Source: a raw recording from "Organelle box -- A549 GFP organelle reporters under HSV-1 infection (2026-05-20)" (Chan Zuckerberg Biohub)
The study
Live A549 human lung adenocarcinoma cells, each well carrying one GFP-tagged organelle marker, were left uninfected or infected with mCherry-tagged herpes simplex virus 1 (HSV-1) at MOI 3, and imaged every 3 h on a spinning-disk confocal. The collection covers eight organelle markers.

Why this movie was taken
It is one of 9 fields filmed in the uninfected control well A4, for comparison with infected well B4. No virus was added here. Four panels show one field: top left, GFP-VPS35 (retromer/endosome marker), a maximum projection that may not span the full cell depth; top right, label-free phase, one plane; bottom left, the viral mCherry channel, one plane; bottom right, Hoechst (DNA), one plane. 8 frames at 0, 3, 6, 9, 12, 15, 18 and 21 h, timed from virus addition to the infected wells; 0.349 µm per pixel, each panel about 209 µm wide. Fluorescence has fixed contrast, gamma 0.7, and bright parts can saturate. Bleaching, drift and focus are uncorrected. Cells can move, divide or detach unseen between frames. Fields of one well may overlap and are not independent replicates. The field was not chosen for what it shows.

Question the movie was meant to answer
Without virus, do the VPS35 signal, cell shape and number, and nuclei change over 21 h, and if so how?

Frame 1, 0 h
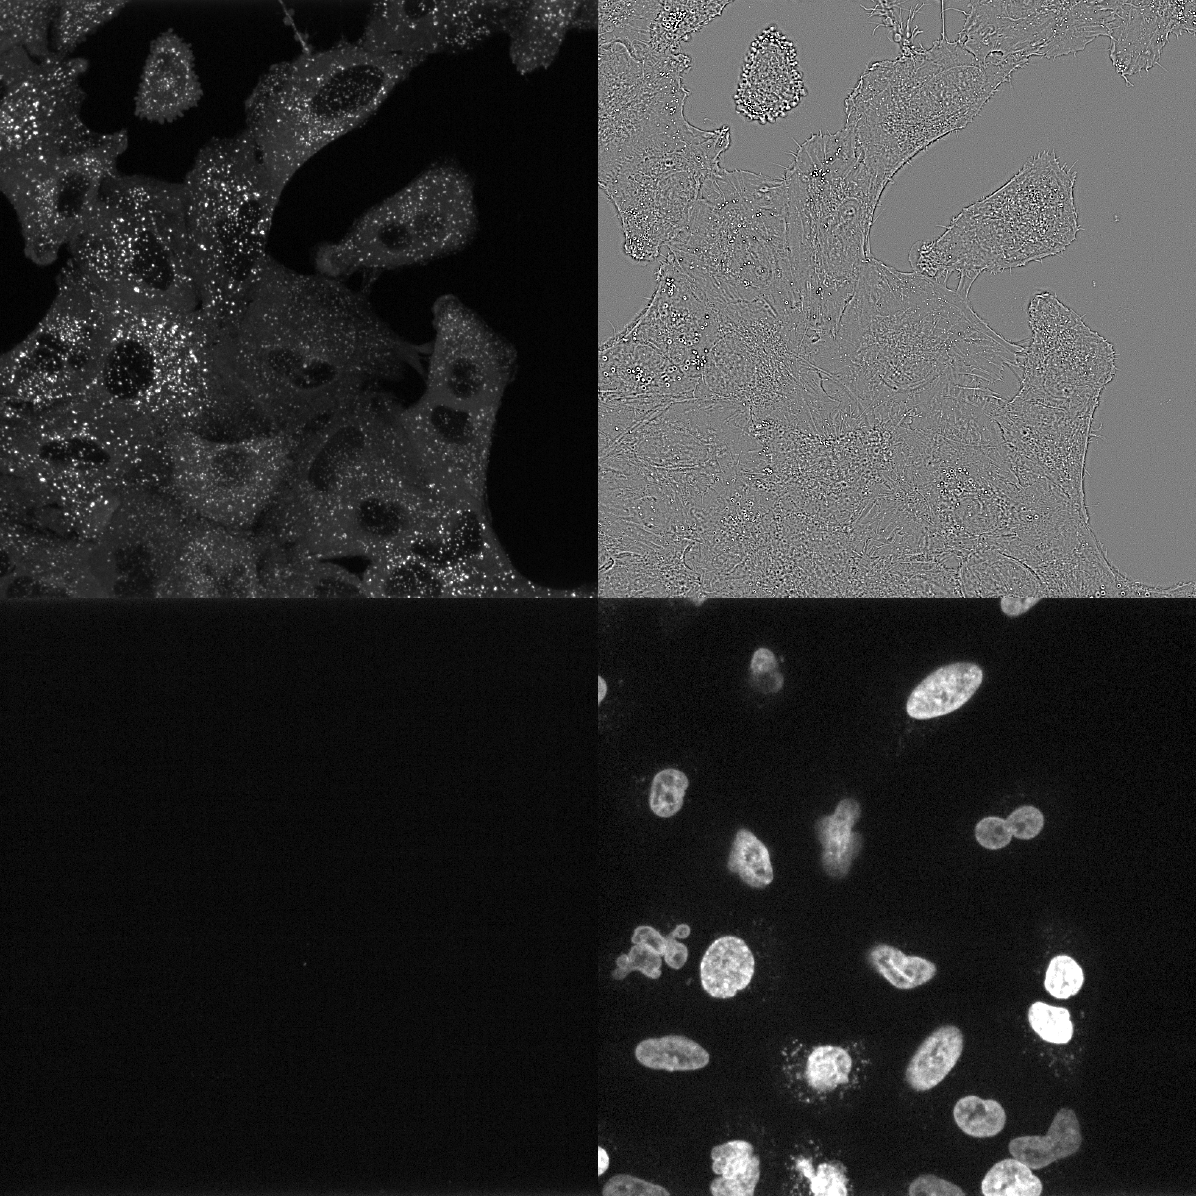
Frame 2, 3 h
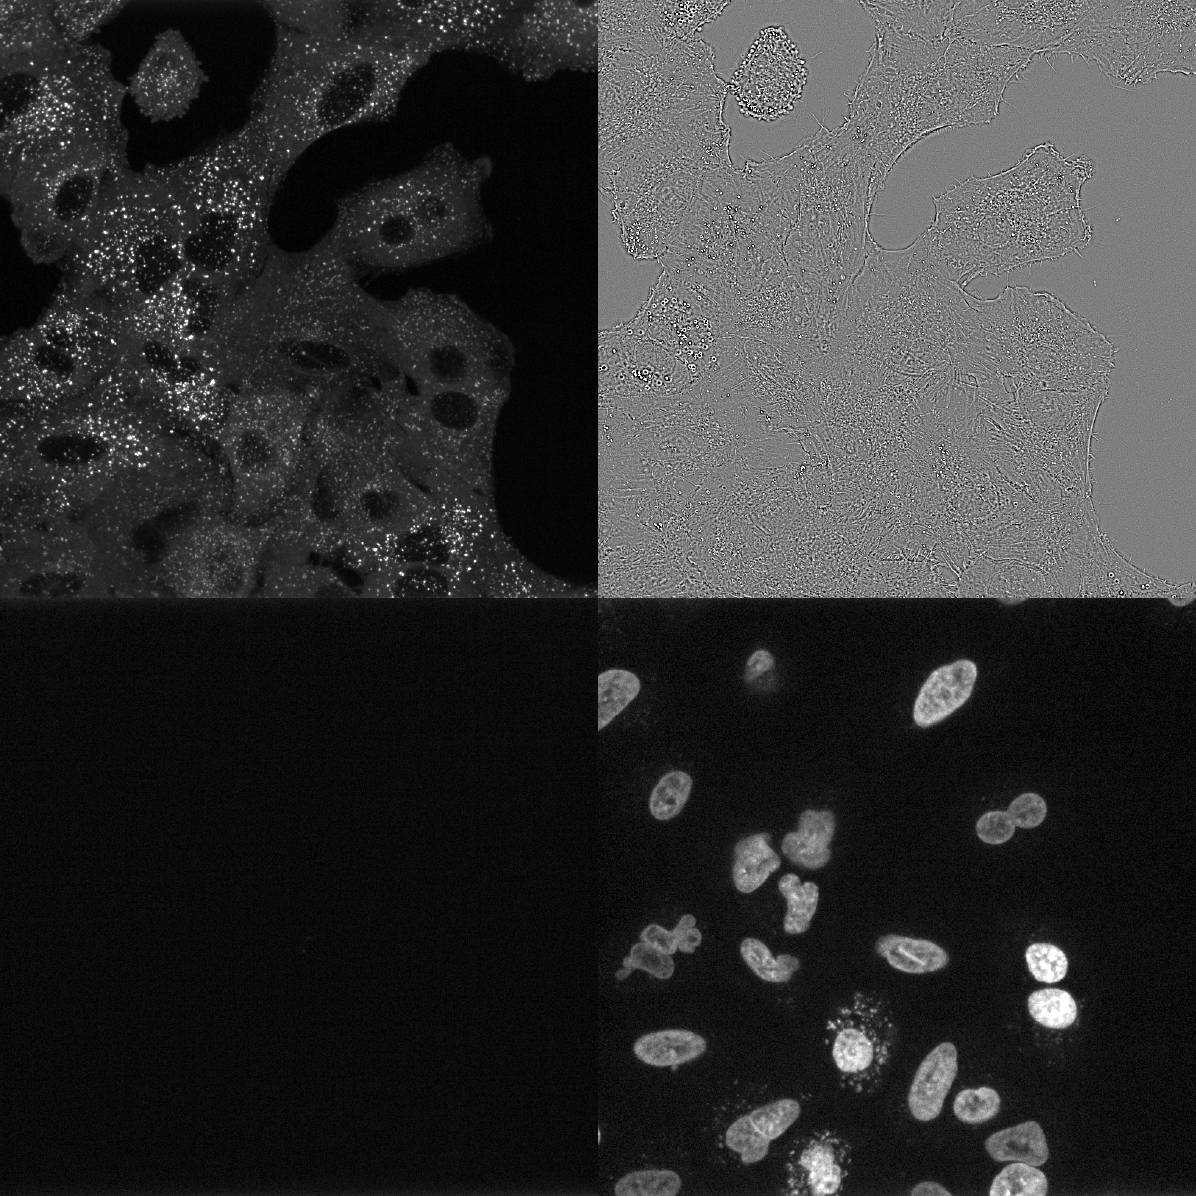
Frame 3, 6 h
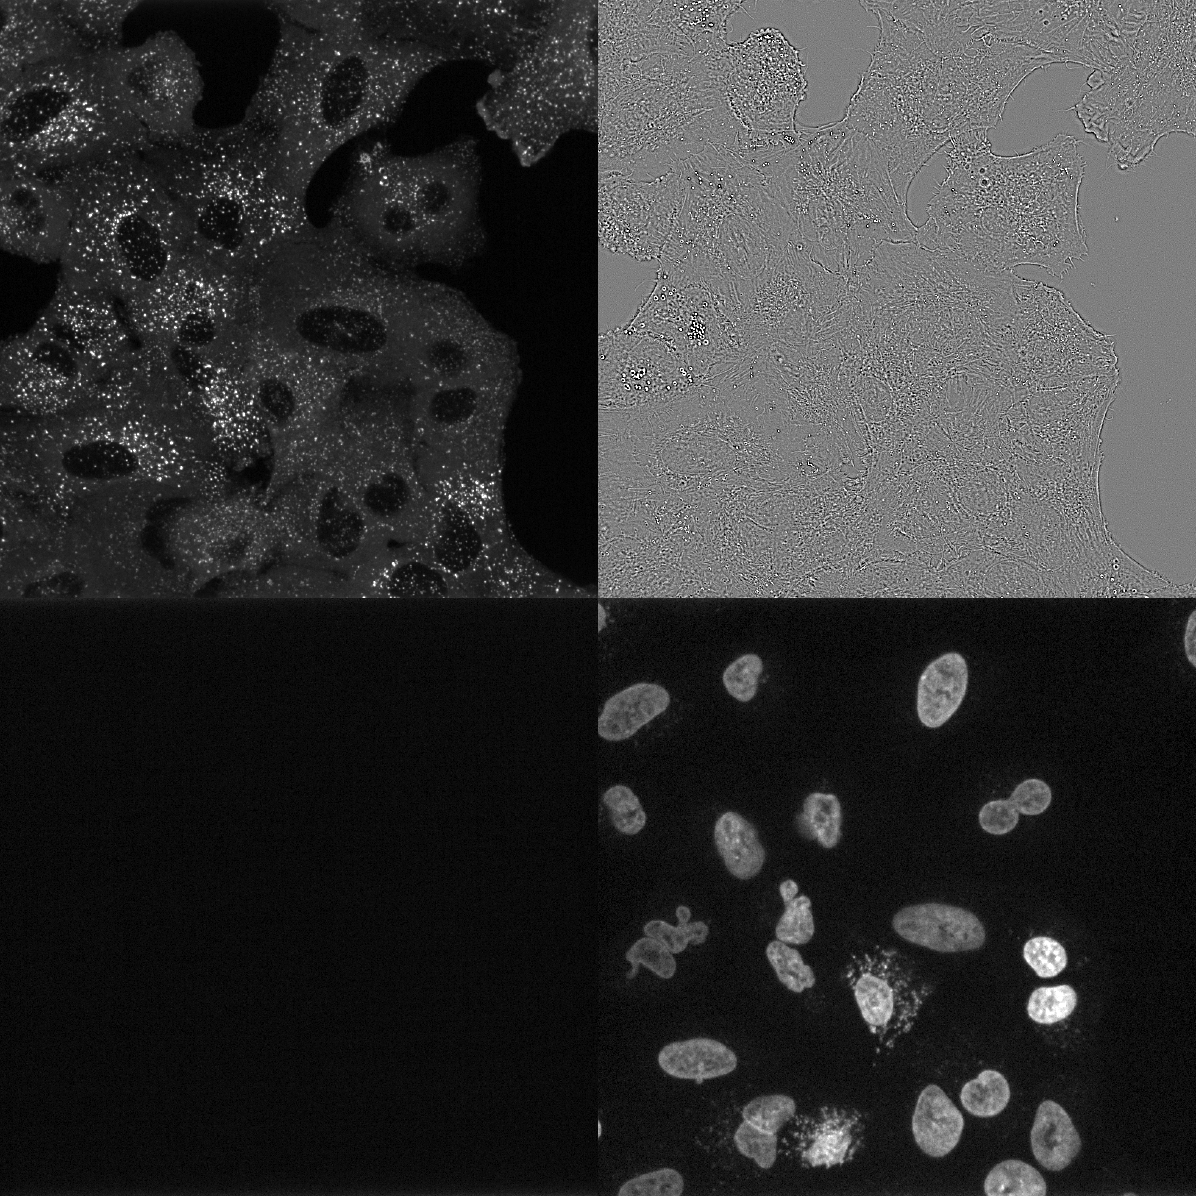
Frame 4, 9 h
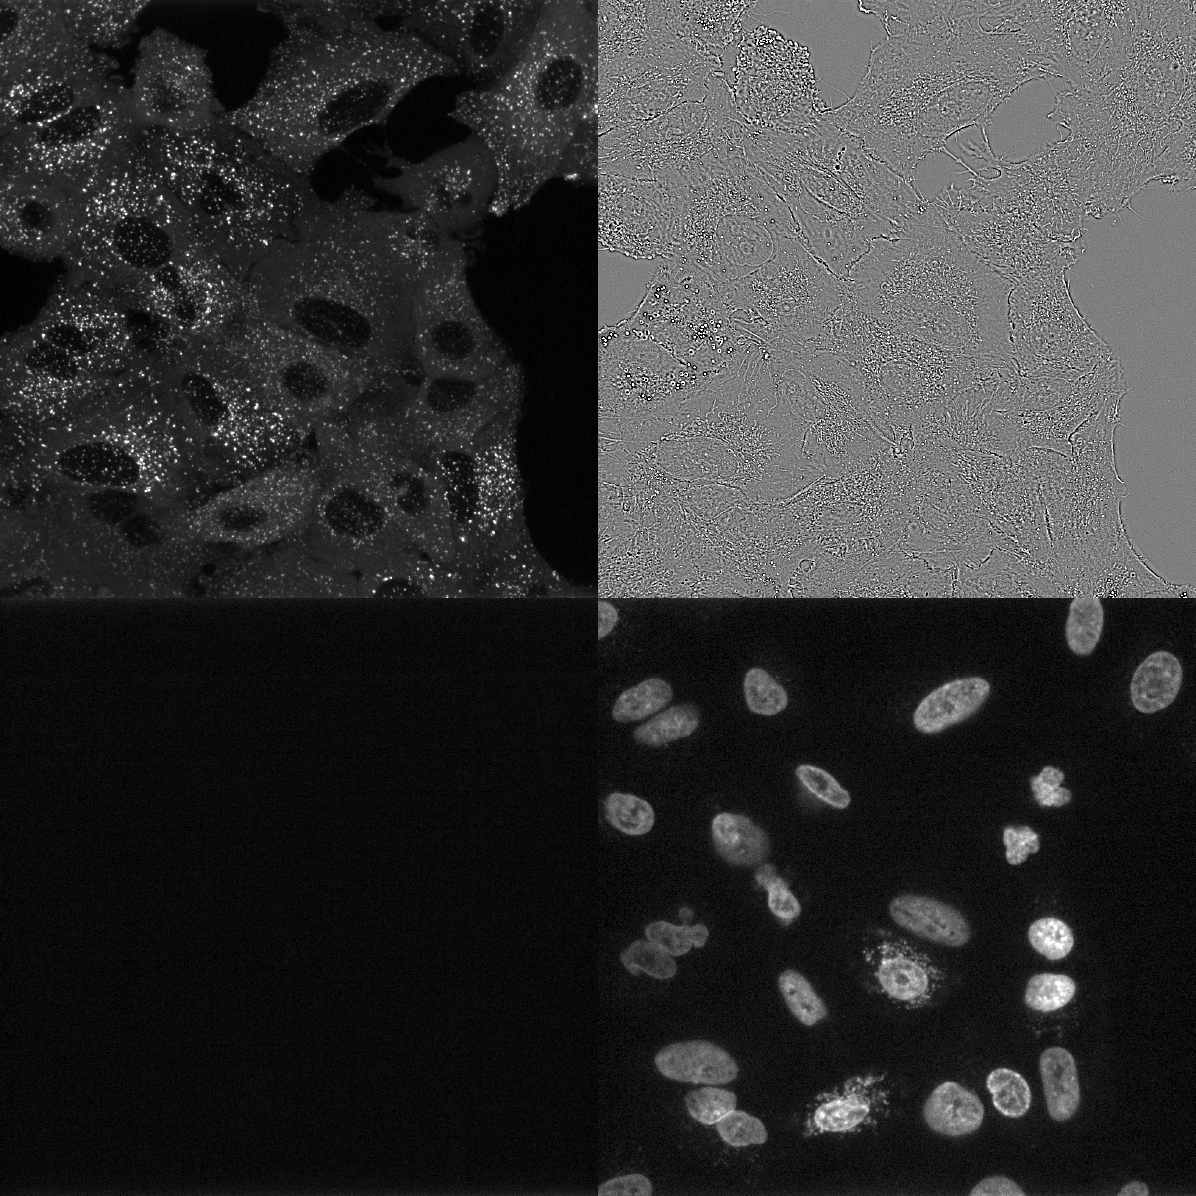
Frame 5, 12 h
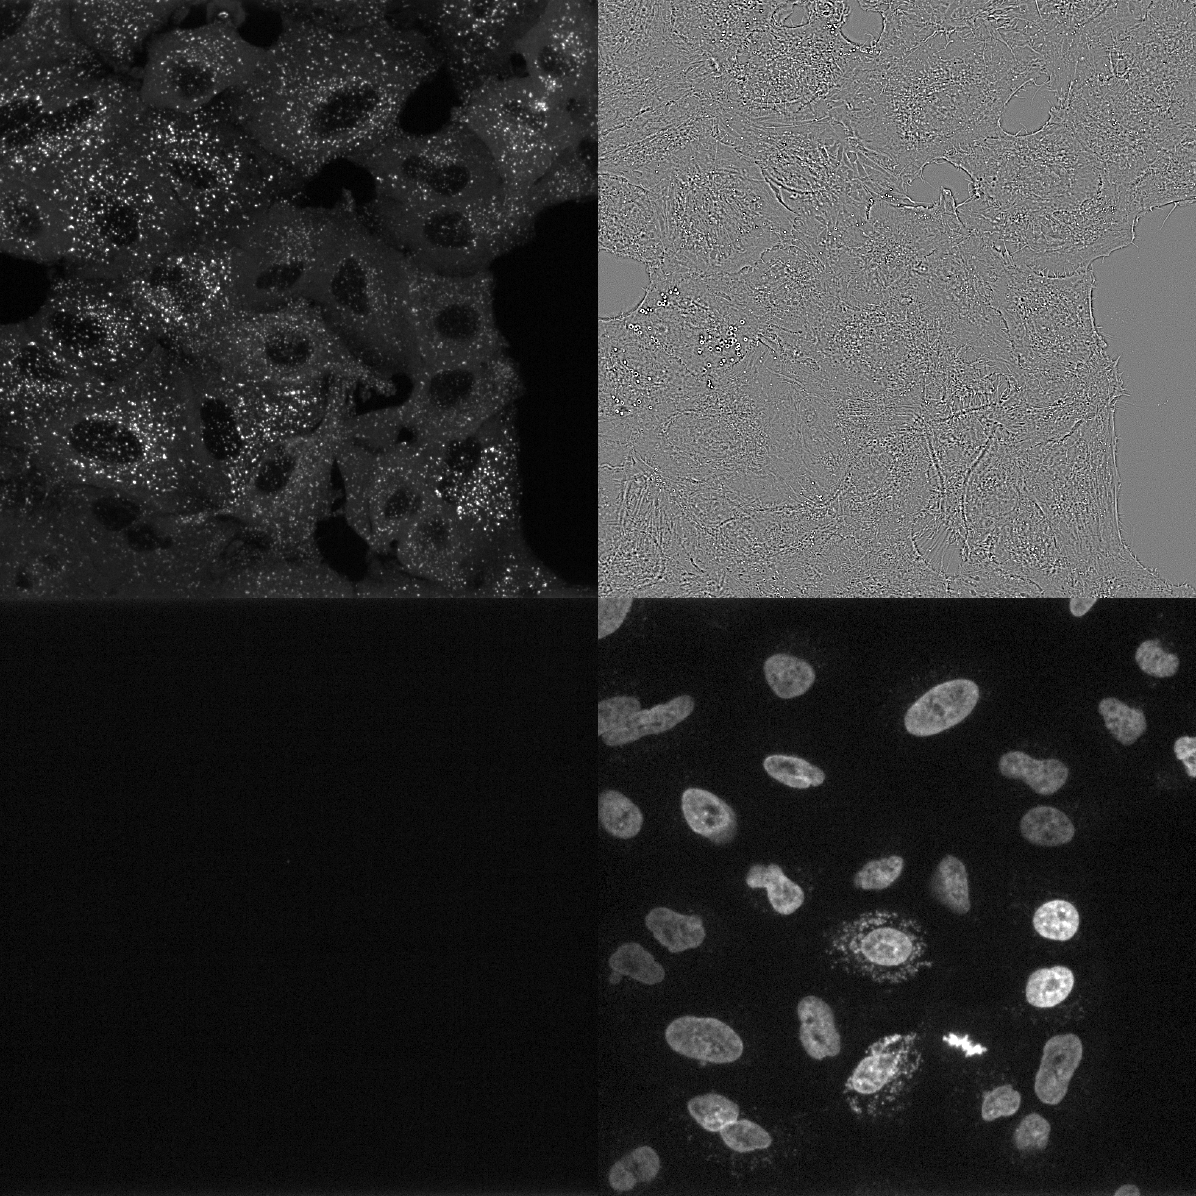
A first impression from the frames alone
Two cells keep dense cytoplasmic Hoechst specks for 21 h without evident division. In the frames the specks travel with each cell, fan out and regroup around its nucleus, and persist while most other cells lack them and neighbours divide. In the better-followed cell the nucleus is brighter than its specks at 0 h, but by 18-21 h the nucleus is dim beside a broad speck cloud. Hoechst can accumulate in acidic organelles and can bind mitochondrial DNA. My inference is a distinct cell state: lysosomal dye storage, enlarged nucleoids, ingested DNA, or cell-associated mycoplasma. The lack of division suggests a link to arrest, but two cells cannot establish one. It matters for the companion experiment, where extranuclear DNA signal could be misread as viral replication or nuclear leakage.

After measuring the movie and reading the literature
DNA-dye specks in cytoplasm: widespread, possibly endolysosomal
Two uninfected cells keep an unusually dense cloud of DNA-dye specks for 21 hours, but by then 65 of 93 measured nuclei in four control fields have at least faint specks nearby, and a modest overlap with an endosome marker suggests, without proving, stored dye or pigment rather than a distinct non-dividing cell state.

The tests that would identify these specks (LysoTracker, a mitochondrial marker, matched-plane GFP, an unstained well, mycoplasma PCR) do not exist for this movie. What follows separates what is seen from an untested cause.

Seen. Two cells in an uninfected A549 field carry dense perinuclear Hoechst specks in all eight frames, moving with the cells. Cell-free areas hold almost none (3 peaks in four fields). Counts rise from 22 to 41-48 in the upper cell, but Hoechst is one plane, so focus could contribute.

The stronger statements fail. The upper cell's nucleus loses a third of its signal while the field median loses half, and individual nuclei range from -14% to -62%. Other cells do not lack specks: about 65 of 93 measured nuclei in four control fields reach one speck per 1000 ring pixels at 21 h, against 18 of 53 at 0 h. Spill-over between neighbours inflates this, and one field falls before it rises. Lack of division says little: nuclei increase only from 21 to 35, and comparison cells also did not divide. In one inferred division elsewhere, a speckled mitotic figure precedes two nuclei, one with a dense cloud.

Cause, inferred. Raw channel correlations mislead because the channels share a camera pattern. Speck-centred tests show coincidence with VPS35 puncta in 4 of 4 control fields, 33-35% against 16-19% at nearby pixels. GFP bleed-through is unlikely, as Hoechst barely changes with GFP brightness. A red excess of about 0.3 grey level, absent from chromatin, appears in 4 of 4 fields. These favour endolysosomal dye or pigment storage, about 58%. Against it, the overlap in the lower cell is weak under rotation (27.5% vs 21.7%), its red excess is about two standard errors, two thirds of specks lack a VPS35 partner, nearly all VPS35 puncta lack a speck, and repeated specks are not independent. GFP is a projection, so some overlap may join different depths.

Mitochondrial nucleoids remain a serious rival (25%): the nearest paper opened reports A549 cells with swollen mitochondria holding clustered nucleoids (PMC7993880). Mycoplasma is unlikely but untested.

The record does not mention specks and has no paper. What is new is small: a 21 h record of graded Hoechst specks with partial VPS35 overlap, in one control well. A dense-speck cell at 0 h in 1 of 2 infected fields opened is a caution that extranuclear Hoechst specks need not be viral DNA.

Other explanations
Mitochondrial nucleoids, about 25%: many small cytoplasmic specks, and A549 cells are known to have swollen mitochondria with clustered nucleoids (PMC7993880). Against: excess VPS35 coincidence and weak red signal are not predicted, but both are small, and no mitochondrial marker exists here; a mixture is possible.
Engulfed or degraded DNA in lysosomes, about 8%: fits VPS35 overlap; does not readily explain specks near most nuclei at 21 h.
Mycoplasma, about 4%: almost no specks in cell-free areas and very uneven load; only PCR excludes it.
Camera pattern or crosstalk, about 3%: a shared camera pattern exists (Hoechst-GFP correlation 0.11-0.15 in cell-free areas) but same-pixel controls in other frames and cell-free peak counts are clean.
Distinct arrested state (about 2% as a separate cause; it could coexist with storage): 2 of 2 dense cells did not divide, but neither did R or T. One counter-event in A4_6: a mitotic figure with cytoplasmic specks at 15 h, then two nuclei at 18-21 h, one of them with a dense cloud; identity across the 3 h gaps is inferred. Speck density correlates positively with nuclear Hoechst at p<0.05 in 3 of 16 field-frames only.

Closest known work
Nearest opened: PMC7993880 (passages). Same: A549, ordinary culture, heterogeneous cytoplasmic mtDNA-bearing bodies. Differs: mitochondrial markers, anti-DNA and EdU, live for about 4 h, not dense Hoechst specks in a few cells over 21 h. What is left as new is small: a 21 h record of graded Hoechst specks with partial VPS35 overlap.
PMC6143240 (passages): DNA dyes such as DAPI label mitochondrial nucleoids in live cells; supports the nucleoid rival.
PMC11468280 (passages): Hoechst above tens of nM slows proliferation; an ordinary reason for slow division, dose here unknown; no cytoplasmic specks in those passages.
PMC6123973 (opened; no match for cytoplasm, lysosome, mitochondria or puncta): Hoechst DNA content in live cells.
Abstract only: PMC6756094 (fluorescent palbociclib trapped in acidic vesicles); PMC12270630 (degraded host DNA spots mimic mycoplasma); PMC11249248 (lysosomal lipofuscin in cultured senescent cells).
No paper found reporting Hoechst lysosomal specks in A549; the search was limited to open papers.

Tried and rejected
Raw pixel correlations of Hoechst with GFP and mCherry around P, Q, R and T: rejected, because cell-free areas alone give 0.11-0.15 and 0.04-0.06. Replaced by speck-centred tests with rotated, nearby-pixel and other-frame controls. Phase at specks: no contrast in P or Q (0.72+-0.84, -0.54+-0.93), which neither supports nor excludes granules. First segmentation merged specks into the nuclei of P and Q, so their counts in a check were discarded. A check stopped after P; a check gave no result.
Could processing have made this? The Hoechst panel is one plane, not a projection or average, so the specks are not projection products; but a single plane means changes in focus can make specks appear or vanish, so rising counts in P, Q and T may not be accumulation. GFP is a maximum projection, so overlaps may join objects at different depths; the density controls reduce this but clustering of both near the nucleus could leave some excess. The 3 h gaps, resizing, gamma and compression limit identity, size and the sub-grey-level red measurement.

